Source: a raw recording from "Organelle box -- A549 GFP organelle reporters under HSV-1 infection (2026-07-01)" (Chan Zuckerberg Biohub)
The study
Live human lung adenocarcinoma A549 cells, each well carrying one GFP-tagged organelle marker, are left uninfected or given mCherry-tagged herpes simplex virus 1 (HSV-1) at MOI 3 and imaged on a spinning-disk confocal.

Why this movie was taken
It is one of 16 infected fields for this marker; 9 uninfected fields (well A2) are the control. It was not chosen for what it shows and may be uneventful. Four panels of one field: top left, GFP-tagged H2BC21, a chromatin marker (the archive's maximum projection, which may not span the whole cell depth); top right, label-free phase, one plane; bottom left, the virus's mCherry, which fills infected cells, one plane; bottom right, Hoechst (DNA), one plane. There are only 7 frames, at 0, 3, 6, 9, 12, 15 and 18 h after virus was added; cells can move, divide or detach unseen between them. Scale 0.351 µm per pixel. Contrast is fixed; fluorescence is shown with gamma 0.7 and the brightest parts can saturate. Bleaching, drift and focus are uncorrected. Fields of one well may overlap and are not independent replicates.

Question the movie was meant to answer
Do chromatin, DNA stain, cell shape and viral mCherry signal change over 18 h after virus is added, and if so when and in which cells?

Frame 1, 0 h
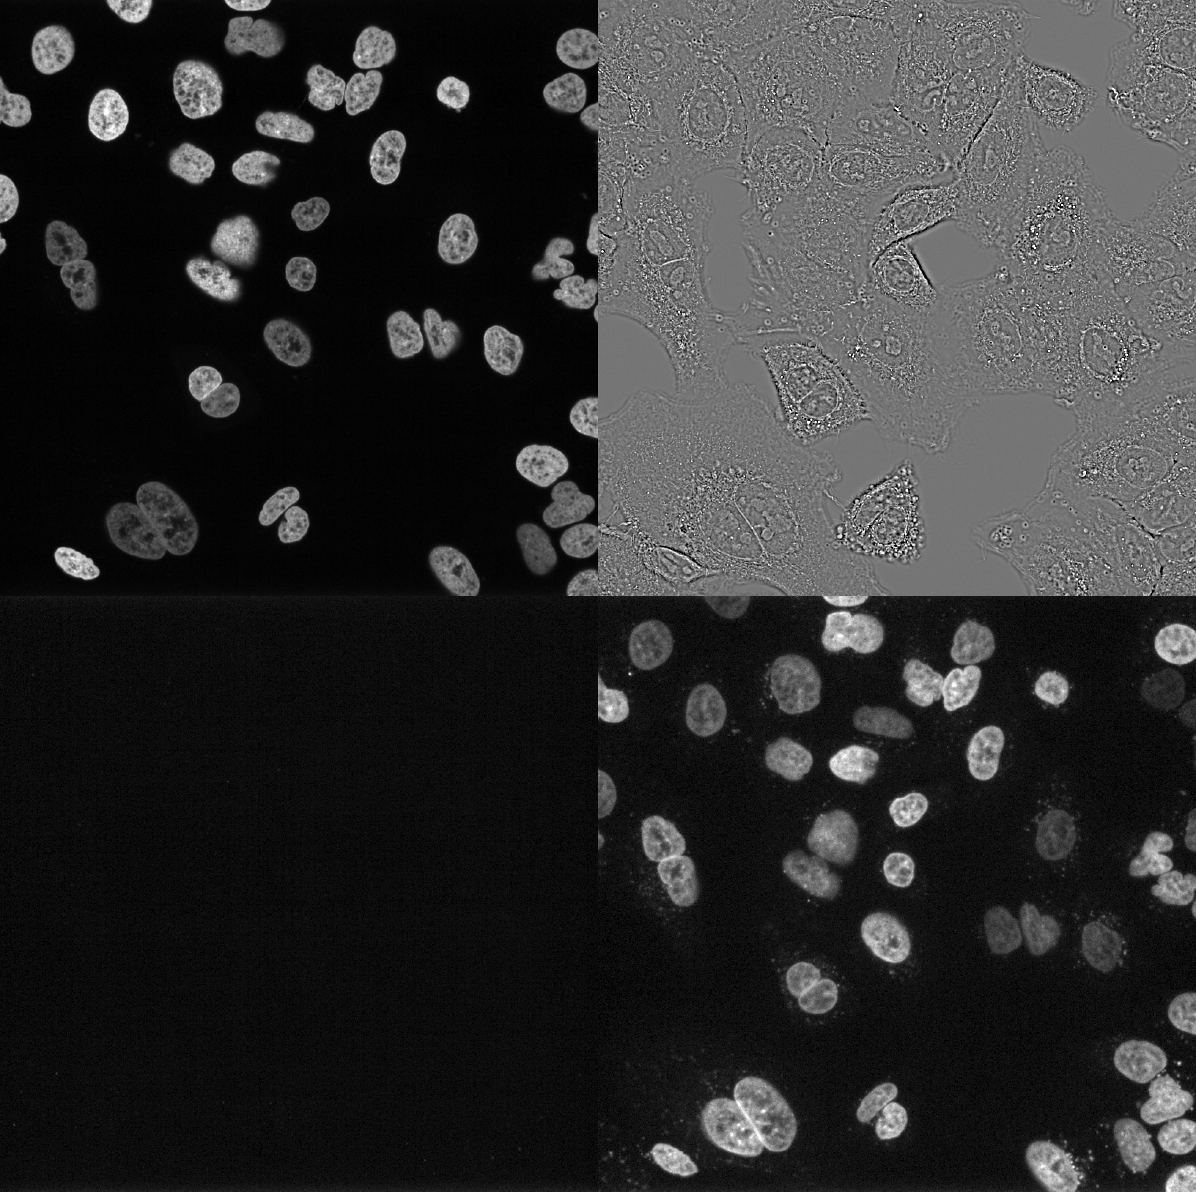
These A549 cells are at the start of an HSV-1 infection that has not yet produced detectable viral protein. H2BC21 is a core histone, so its GFP tag shows DNA packaged in nucleosomes, while Hoechst reports DNA directly. From other work, HSV-1 capsids travel to nuclear pores and release their genomes inside, where viral transcription and DNA replication build compartments that enlarge and push host chromatin toward the nuclear rim. The mCherry should appear only once a cell expresses viral genes, so the experiment can ask whether chromatin and cell shape change before, with or after that.

For now, mCherry is at background throughout the field. The cells form a spread, incomplete sheet with open gaps, though a few are more compact and granular. Chromatin fills the nuclei as a fine mesh interrupted by dark holes, probably mostly nucleoli, with no general collapse to the rim. No nucleus is clearly in mitosis. Several cells appear binucleate or have lobed nuclei, including one very large cell with two big nuclei, so irregular nuclear shape precedes infection. That pair is dim for H2B-GFP yet bright for Hoechst, probably because tag expression differs between cells. Faint Hoechst specks around some nuclei could be mitochondrial DNA or dye in vesicles.

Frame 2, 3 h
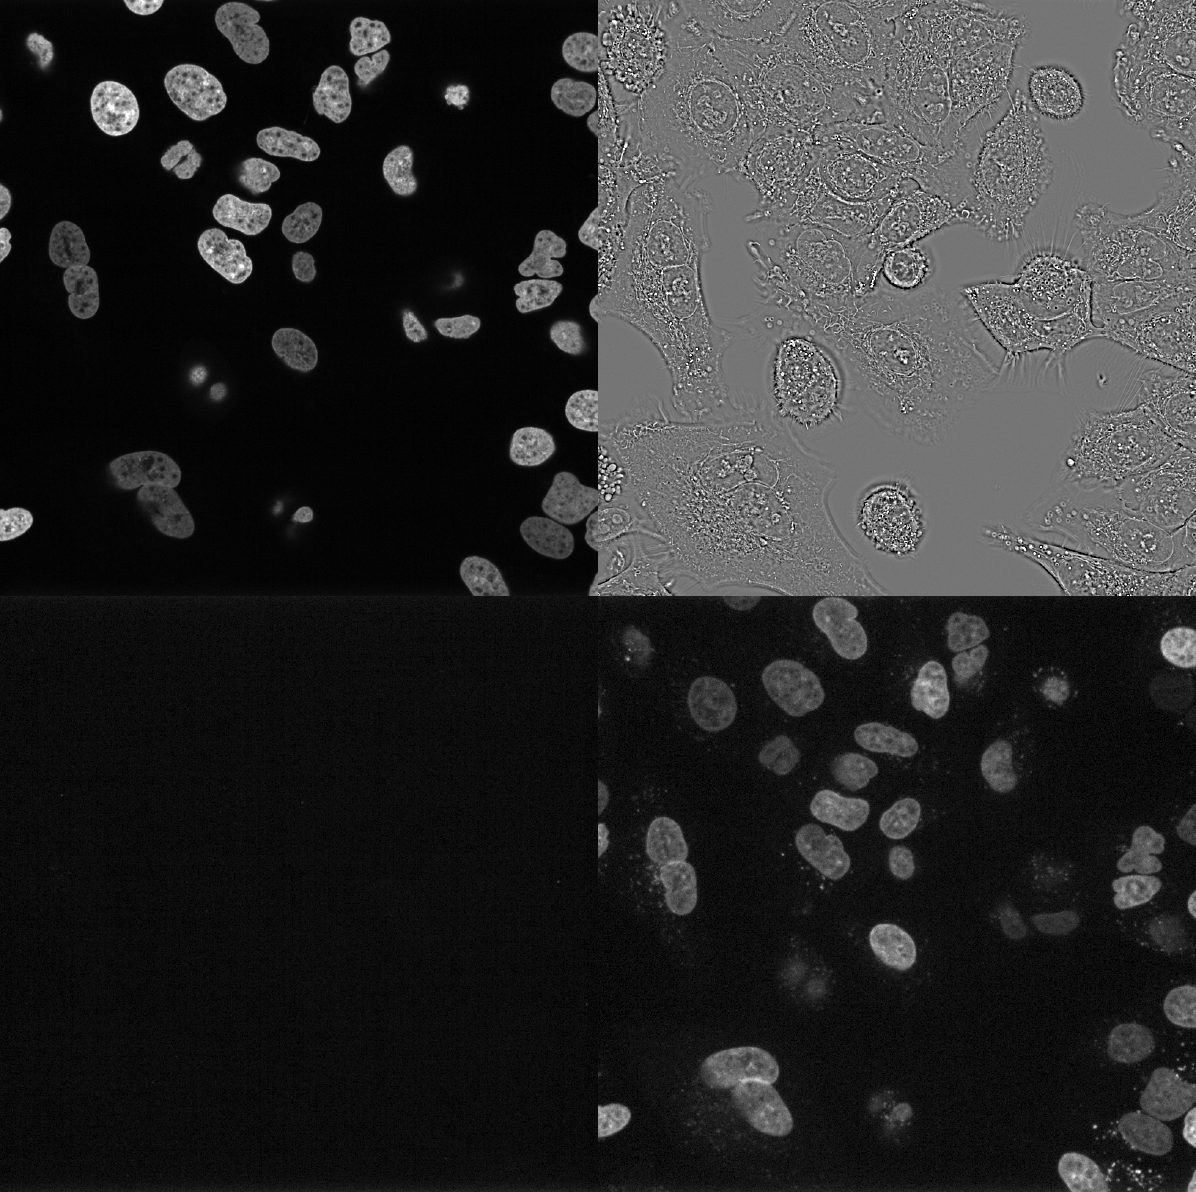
A549 cells have begun to lose their spread shape before any detectable viral mCherry, which is still at background throughout the field. Most of the compact, granular cells seen earlier have now rounded up, at least one well-spread cell has contracted, leaving spiky retraction fibres, and the upper-left cell has rounded with blebs all around its edge. This suggests weakening adhesion and actomyosin contraction. Cell cover falls only modestly, from about 83% to 77% of the field. Uninfected fields instead spread over the same three hours, and the rounded cells clearly seen there were mostly in mitosis, so a general imaging stress is unlikely. Infection is the probable cause, although two other infected fields lost almost no cover by now and handling of this well cannot be excluded.

The rounded cells' nuclei look small, dim or blurred, including two sets of paired nuclei. They may be shrinking, but rounding would also lift them out of the imaged depth. None shows a mitotic plate, so division is an unlikely explanation.

In many spread cells, the irregular gaps in H2B have become smaller, rounder holes, with a few brighter chromatin spots. Nucleolar remodelling or early viral compartments could do this; neither is marked here. Chromatin has not generally moved to the rim, and the giant binucleate cell remains spread.

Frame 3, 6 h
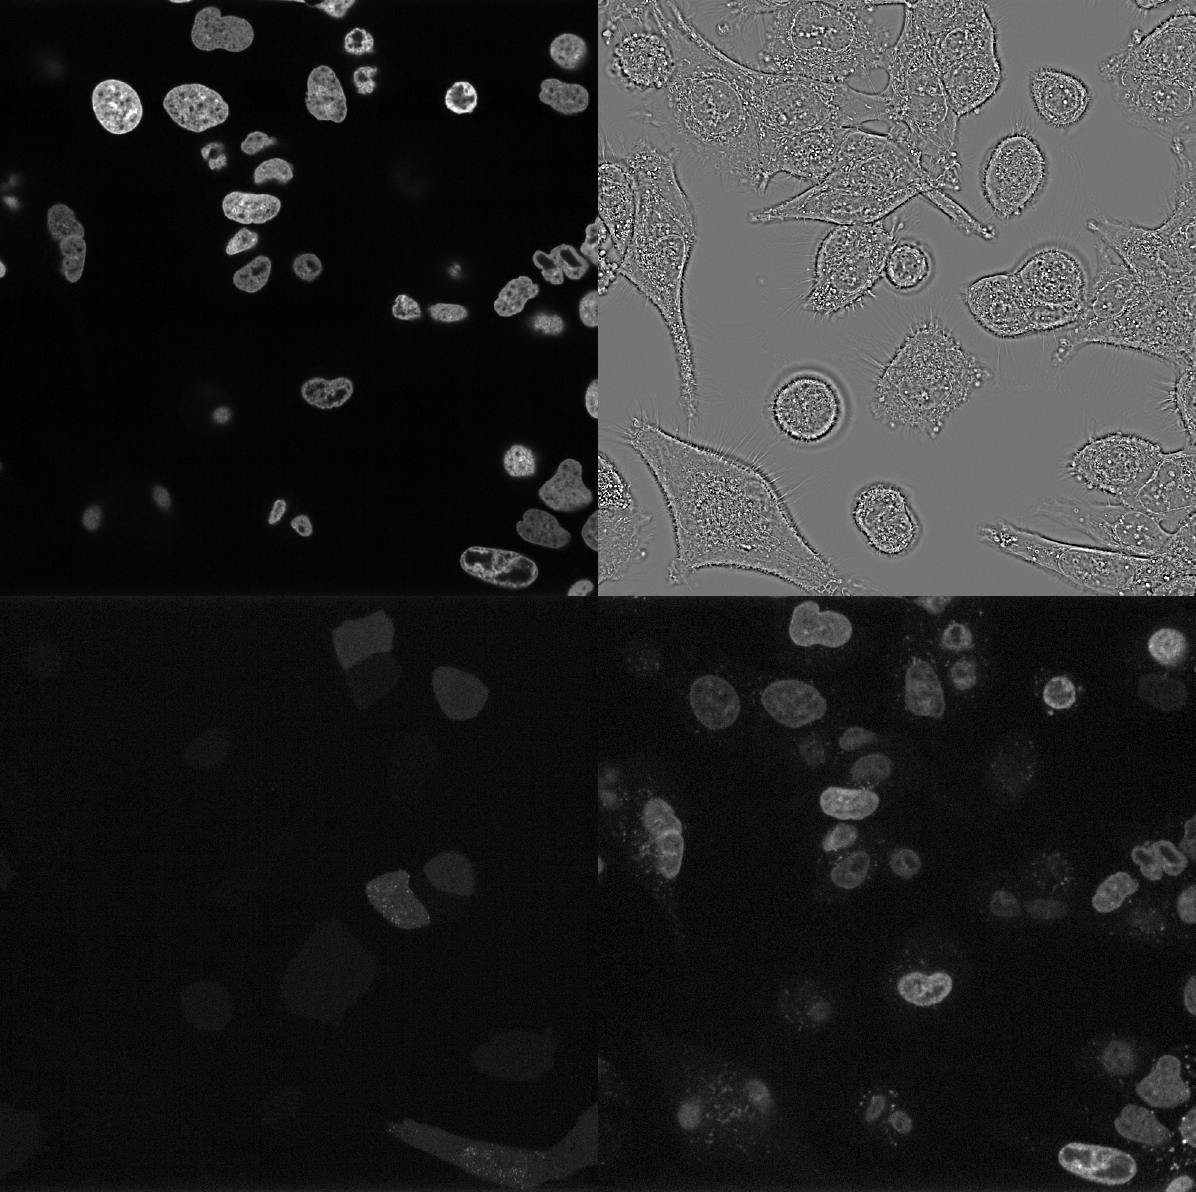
Infected A549 cells are pulling in across the field as viral protein becomes detectable. Cell cover drops from about 77% to 64%, opening wide gaps, while uninfected sheets keep spreading. mCherry has appeared at uneven levels: clearly in about a dozen cells, two of them with bright puncta of unknown nature, and just above background in a few more. Several nuclei have also been hollowed out. In the elongated cell and in the newly contracted central cell, chromatin that filled the nucleus at 3 h now forms a rim and strands around large voids, and the upper rounded cell shows a chromatin ring. Hoechst is low in the same voids, so host DNA, not just tagged histone, is displaced. Growing viral replication compartments probably cause this; their viral DNA may stain weakly.

The link is not one-to-one: one pair of lobed nuclei is hollow without clear mCherry, while a faintly mCherry-positive cell keeps mesh-like chromatin. The reporter may lag or be below detection.

The giant cell has now retracted to a spiky polygon with smaller-looking, blurred nuclei and mCherry barely above background. Several cells already rounded at 3 h are now positive, favouring infection as a cause of rounding.

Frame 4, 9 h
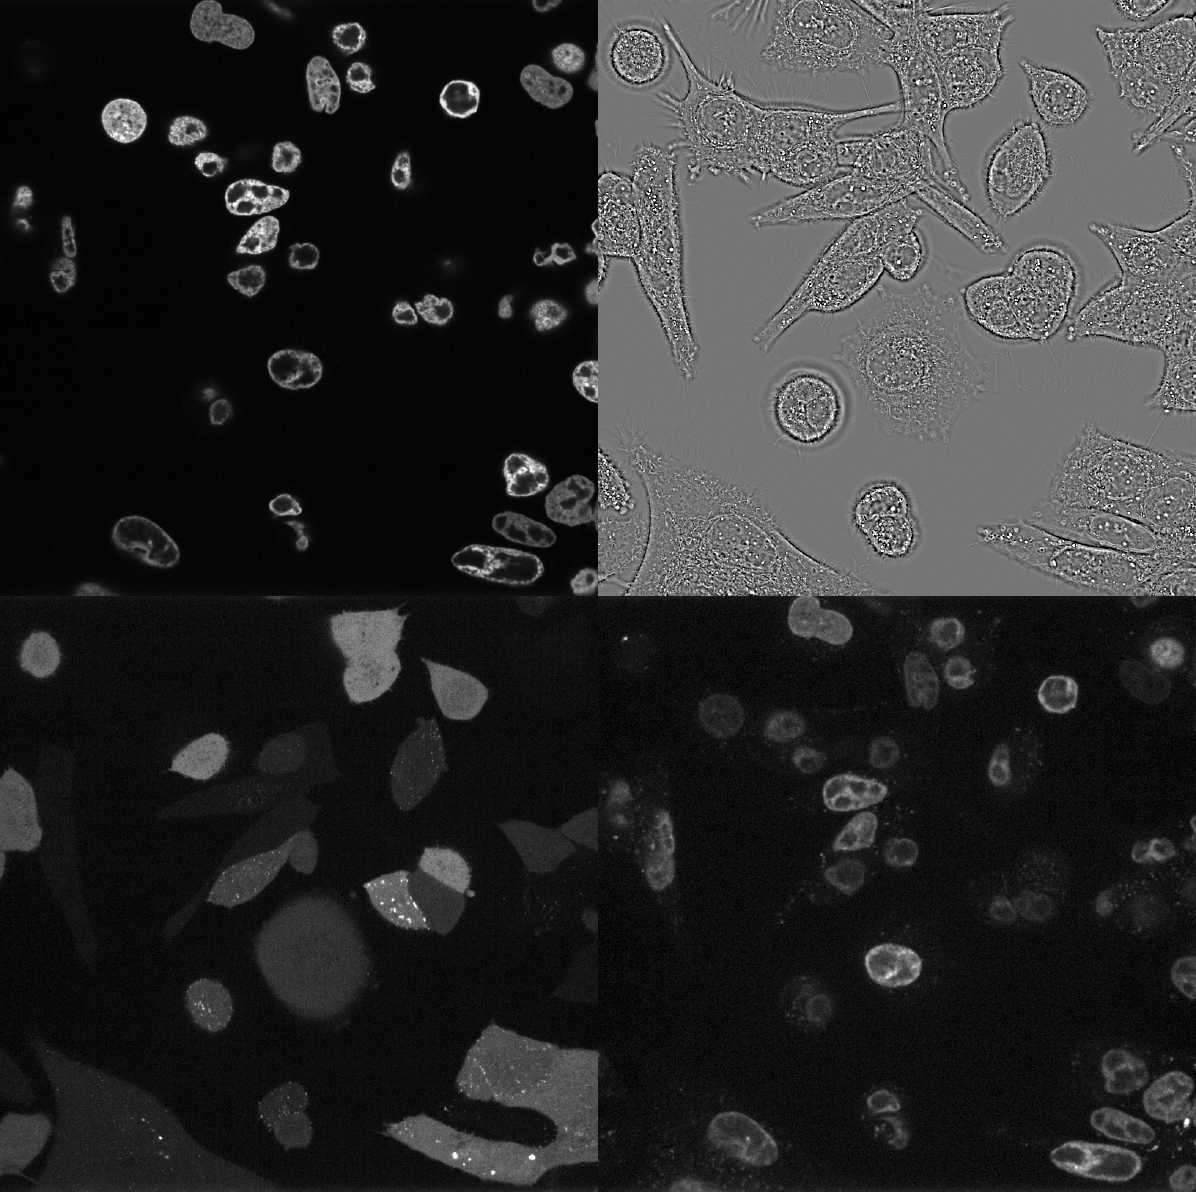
Infection has moved from a minority of cells to nearly all of the field: 34 of 38 visible nuclei now lie in mCherry signal above background, about 24 of them well above it, and most of the cells positive at 6 h are clearly brighter, so viral protein is still accumulating. Most nuclei now have large rounded voids with H2B and Hoechst confined to a rim and connecting strands, as expected if replication compartments are growing, though none is marked. A slim cell squeezed between two bright neighbours has a hollowed nucleus but almost no mCherry, so chromatin displacement can precede detectable reporter. The bean-shaped nucleus at the upper edge and a round nucleus at the upper left keep their mesh without clear mCherry, perhaps uninfected or delayed.

Contraction is partly reversible. The central cell has respread a thin margin, its footprint growing from roughly 830 to 1,260 µm². The giant cell has flattened, with one large, hollow nucleus in focus, but remains a polygon far short of its 3 h spread; its nuclei at 6 h were probably out of focus rather than shrunken. Total cell cover has not recovered, and other cells have become more elongated. Puncta have enlarged in one cluster cell and begun to line its border, possibly from reporter collecting in lysosomes or at viral assembly sites.

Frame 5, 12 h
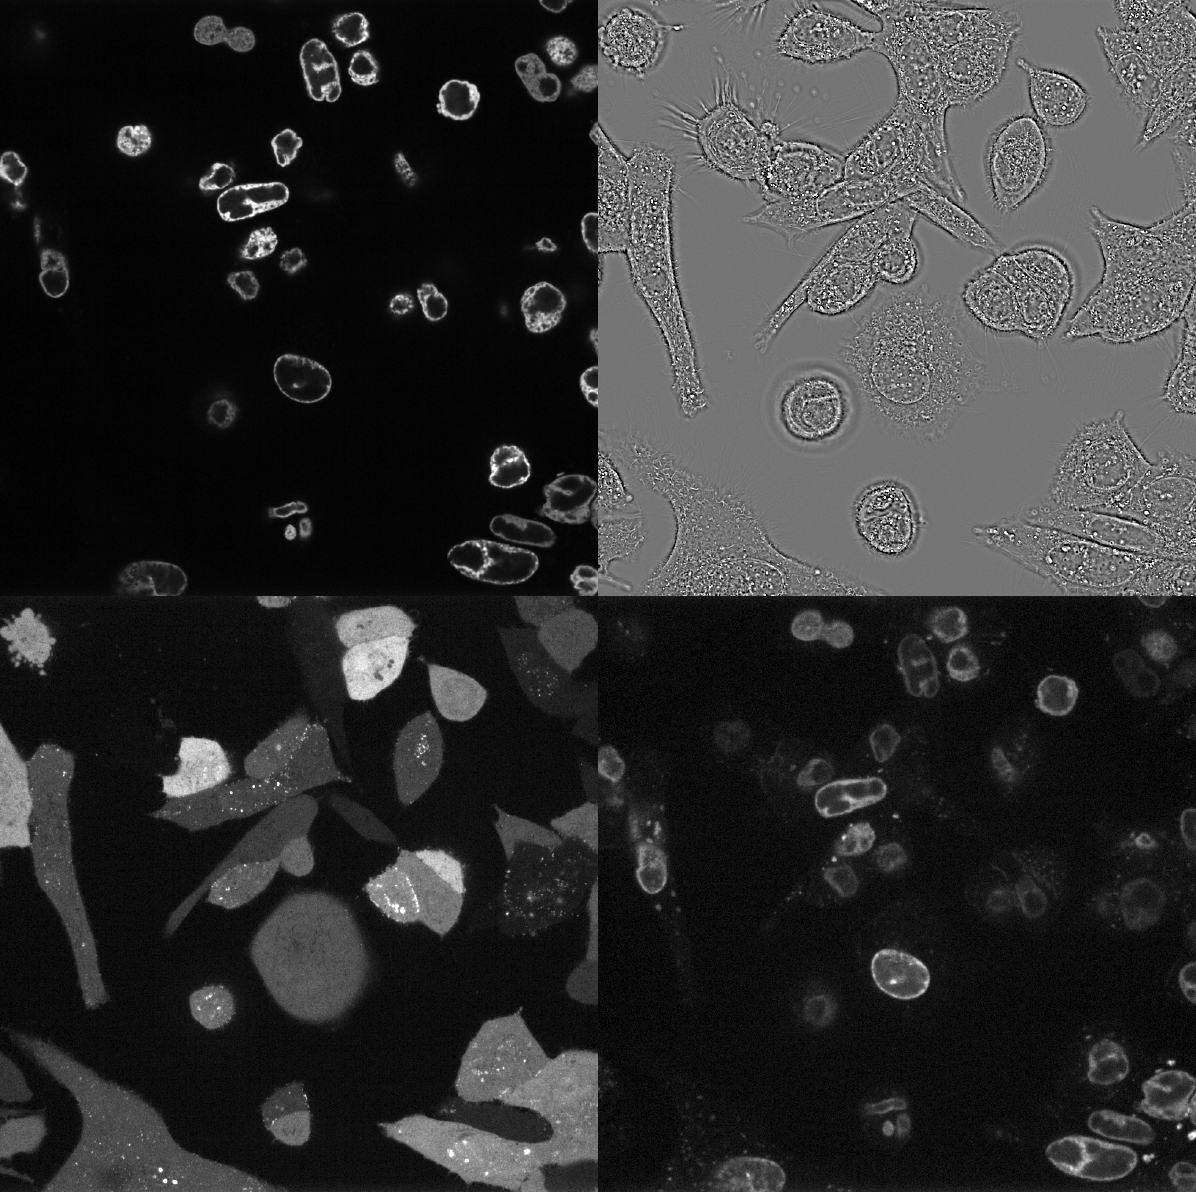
Infection is now late in most A549 cells: diffuse mCherry has risen in most positive cells, and puncta are more numerous. In the central cell, the strands that crossed the nucleus at 9 h have largely gone, leaving a thin H2B and Hoechst rim around one void, as if separate replication compartments had merged; small compartments are known to coalesce (PMC6832731). Its nuclear outline has grown from about 230 to 285 µm². Hoechst leaves the void less completely than H2B, as weakly stained viral DNA or out-of-focus light would allow. The upper elongated nucleus has gone from small holes to large voids while its cell shows only faint mCherry. The slim hollow-nucleus cell is now measurably positive but much dimmer than its neighbours, so its reporter is both late and weak.

Puncta in one cluster cell form a clear line along the border with its neighbour. In other epithelia HSV-1 directs virions to cell contacts (PMC7503644), but these could be vesicles. The lower rounded body now shows two mCherry levels divided by a straight border, so its paired nuclei probably belong to two attached cells.

The upper-left rounded cell, smooth at 9 h, is blebbing again as it did at 3 and 6 h, suggesting repeated cortical stress rather than a first sign of death. Two cells without clear mCherry have also contracted: the bean-shaped nucleus is now dumbbell-shaped, and a neighbour's nucleus is smaller and clumped. Stress or unreported infection could explain both.

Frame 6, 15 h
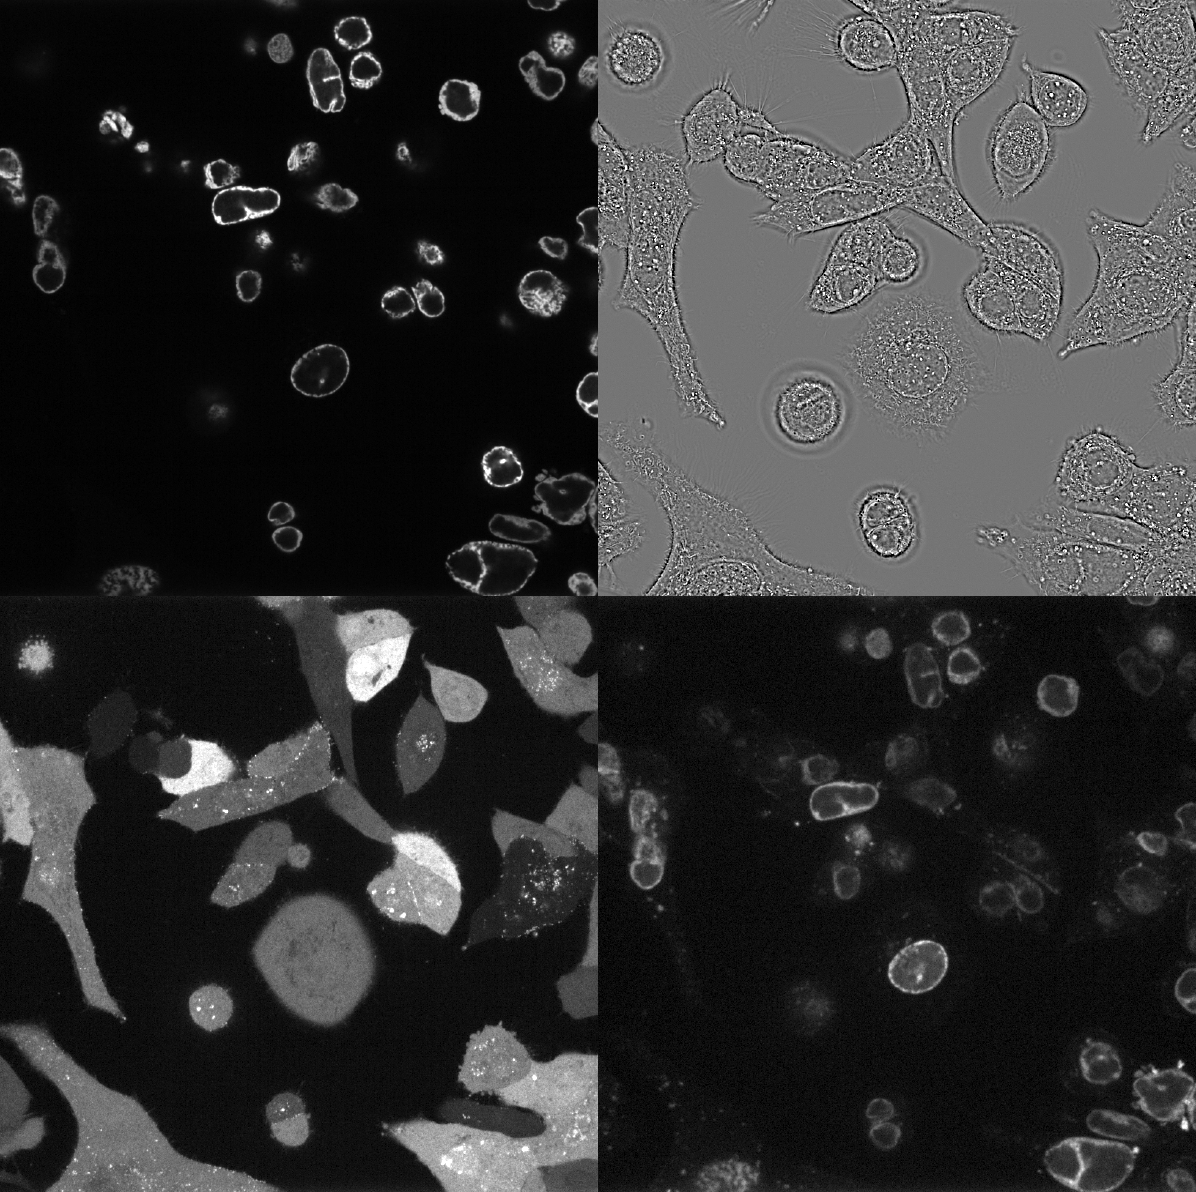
Late infection is contracting some A549 cells while others keep accumulating viral protein. mCherry has risen in the cell around the upper elongated nucleus, in the slim cell above the central one and in the long cell at the left edge, so their slow signal was partly delay. The contracted cell with the clumped nucleus, without clear mCherry at 12 h, is now faintly positive, favouring unreported infection there. Its chromatin has become coarse H2B ribbons that stain only weakly with Hoechst, unlike the bright, dense DNA expected of apoptotic condensation. The small H2B bodies beside it lie mainly in a neighbouring, separate rounded cell, so they are not evidence that this nucleus fragmented. The dumbbell-nucleus cell has rounded up without clear diffuse mCherry, though a few mCherry specks now sit on it; its chromatin keeps a fine mesh and its state remains unexplained.

The upper-left blebbing cell is more compact but still holds mCherry, so its membrane has probably not ruptured. Near the lower right, a cell that had been contracted at 6 h and spread since then has contracted again with a spiky edge, and a neighbouring hollow nucleus has small H2B- and Hoechst-positive protrusions, perhaps from a weakened envelope. The border puncta in the cluster have thinned, suggesting mobile vesicles or released material. The central cell stays spread around its rim-only nucleus, so emptying the nuclear interior does not by itself cause detachment.

